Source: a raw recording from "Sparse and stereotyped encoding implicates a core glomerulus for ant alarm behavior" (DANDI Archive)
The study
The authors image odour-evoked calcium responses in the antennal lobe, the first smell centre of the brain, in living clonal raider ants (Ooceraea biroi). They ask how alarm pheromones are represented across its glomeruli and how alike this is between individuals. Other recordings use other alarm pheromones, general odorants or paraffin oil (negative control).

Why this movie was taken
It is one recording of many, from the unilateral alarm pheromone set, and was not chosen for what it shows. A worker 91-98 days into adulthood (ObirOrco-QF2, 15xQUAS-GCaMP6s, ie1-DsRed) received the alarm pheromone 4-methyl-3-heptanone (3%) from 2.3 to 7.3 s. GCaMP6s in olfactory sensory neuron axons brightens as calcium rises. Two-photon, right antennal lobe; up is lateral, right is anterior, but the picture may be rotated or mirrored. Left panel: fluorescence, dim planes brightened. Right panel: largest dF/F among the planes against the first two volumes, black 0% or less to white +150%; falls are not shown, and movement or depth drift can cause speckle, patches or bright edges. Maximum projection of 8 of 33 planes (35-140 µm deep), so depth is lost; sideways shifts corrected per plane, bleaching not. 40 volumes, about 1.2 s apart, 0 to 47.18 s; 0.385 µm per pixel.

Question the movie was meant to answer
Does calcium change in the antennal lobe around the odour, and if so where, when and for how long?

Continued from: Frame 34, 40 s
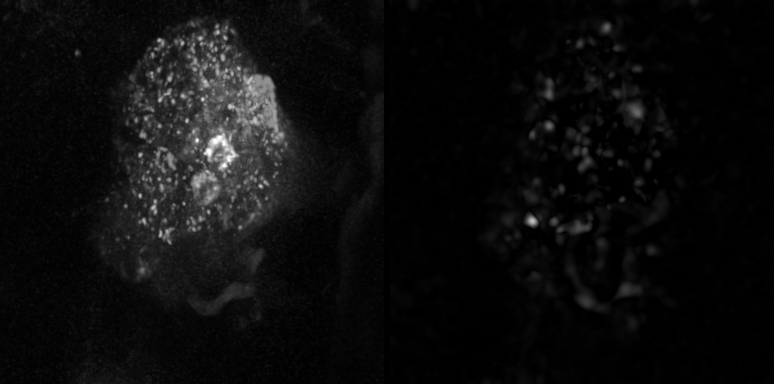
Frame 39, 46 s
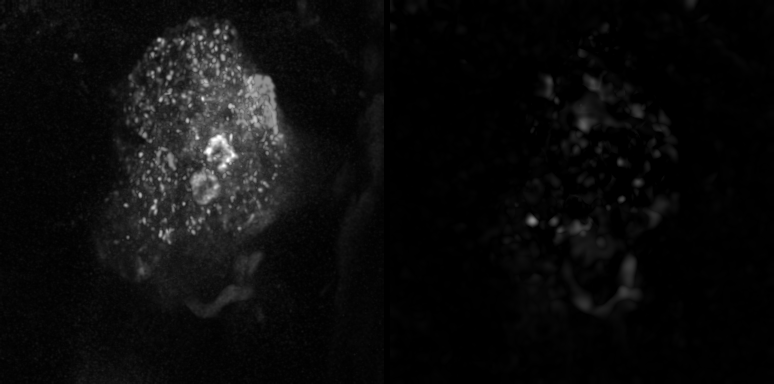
The sensory terminals stay near rest to about 39 s after the odour ended, with no second glomerular response. Grains around both rings and the lumpy band near the lower margin nearly vanish together at 42 s, then return in much the same places one volume later. Calcium reported by GCaMP6s should not switch off and on so quickly across separate sites, so this is probably tissue moving through the sampled depths.

The compact spot on the side that held the odour response never leaves its place, but has dimmed by about a third since 41 s. Fading local calcium and puncta slipping out of the sampled depths both fit, so its cause stays open. The spot near the smooth edge patch, uncertain at 40 s, has weakened. A diffuse patch beyond the brighter ring has lasted since 44 s, too faint to call a response.

In these planes, the alarm pheromone therefore drove one convincing glomerulus-sized site and probably a weaker neighbouring oval, from about 6 s until roughly 27 s, far outlasting the odour pulse. The paired spot still has not returned to baseline, so it is a doubtful third.

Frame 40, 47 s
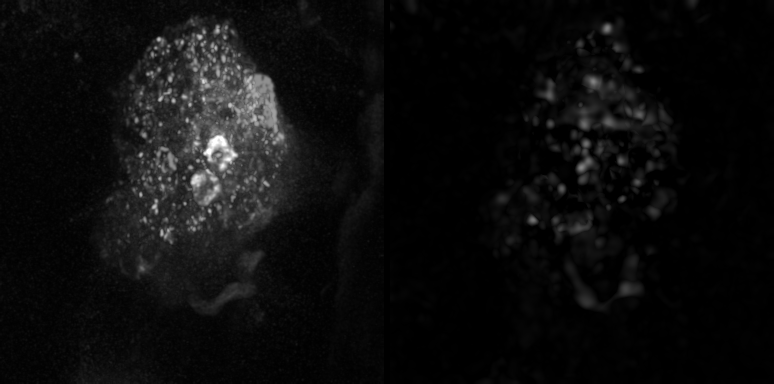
The sensory terminals end the recording with no established second glomerular response, about 40 s after the odour ended. Grains of raised signal appear across much of the lobe within this last volume, most clearly beside and beyond the brighter ring. That ring looks fuller, the smooth edge patch more even, and the strands below the lobe change form at the same moment, so puncta and neuropil shifting in depth are the likeliest cause. A weak, lobe-wide calcium rise cannot be excluded, because no later volume tests persistence.

The side that held the odour response shows only faint haze and broken arcs, not the compact, filled oval of the driven glomerulus. The compact spot there keeps its place but dims further, to well under half of its 33 to 35 s strength, without settling whether it marks local calcium or displaced puncta. The diffuse patch beyond the brighter ring persists and broadens, but it does so with the surrounding grains, which weakens it as a separate calcium signal.

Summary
Olfactory sensory neurons carry odour signals from the antenna to glomeruli, where calcium entry triggers transmitter release. GCaMP6s here reports that input. At rest (0 s) their terminals form a punctate neuropil with two bright rings. No convincing response appears before about 6 s. One compact, glomerulus-sized cluster, about 9 µm across, near the margin opposite the smooth edge patch then brightens, reaching roughly +100% by 7 s. It peaks at about 8 to 10 s, just after the odour ends at 7.3 s, declines slowly to about 17 s and faster from 18 s: to about half its peak by 21 s, a quarter by 25 s and nearly baseline by 27-28 s. A neighbouring oval rises and fades with it more weakly. A paired spot on the same side starts a volume earlier, during a depth shift, is strong again at 28 s and never returns fully to baseline, so it is doubtful. Later signals, including the strong band at 28-31 s, come and go between volumes as other tissue changes form, so they are probably depth shifts. Scattered grains at 47 s are probably the same. A 4 µm spot that appears at 33 s and lasts to the end is unexplained. No second glomerular response is established.

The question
Partly answered. Sensory-terminal calcium very probably rises around the odour in one glomerulus-sized site near the lobe margin, with a weaker neighbouring oval. The rise begins about 3.7 s after odour onset, stays above half its peak for about 15 s and is nearly gone after about 20 s. Frames at 0, 7, 12, 21, 25 and 27 s show this; 12 s shows the sites best. Onset and duration are uncertain by a volume or more. Depth movement obscures weak responses and part of the decay, and only 8 of 33 planes are shown. Few active sites agree with the sparse alarm-pheromone maps reported for this species (PMC11265976). However, in a second recording of this ant with the same odour, the matching site did not brighten; that recording shifts strongly in depth, so it neither confirms nor excludes the response. Without a paraffin oil comparison, odour specificity and total glomerulus number remain open.

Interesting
1. The main response starts late and outlasts the odour. In two other ants given this odour, and in this ant given 4-methyl-3-hexanol, compact sites also started late (about 6 to 8.5 s) and took until roughly 20 to 28 s to halve, so the timing is not peculiar to this cluster. Slow odour delivery and lingering odour could explain both; sustained receptor activation, slow calcium clearance or release from internal stores, which prolongs responses to 5 s odours in fly sensory terminals (PMC3226658), could add to the tail. I am fairly sure of the persistence, but not its cause. Measuring odour at the antenna, varying pulse length and recording sensory neuron spikes would separate these.

2. The neighbouring oval rises and fades with the main cluster, about 10 µm from it. It could be an adjacent glomerulus receiving related receptor input, or another part of the same one. I am moderately sure it responds, but unsure of its identity. Plane-by-plane traces, repeated trials and a glomerular map of the same lobe would tell.

3. The late spot at 33 s appears within one volume as new bright puncta, while most puncta around it stay the same, and weakens after 41 s. It could be calcium in a few terminals, or varicosities that moved locally. I am sure it appears, but not why. All 33 planes, and a calcium-insensitive marker in the same axons, would tell.

4. The two brightest resting structures, hollow rings about 10 µm across, show no matching odour response. They may be glomeruli with terminals in their rind, tuned to other odours, or cells or reporter deposits. The rings are certain; their identity is a guess. Synaptic and Orco staining, plus a broader odour panel, would test this.

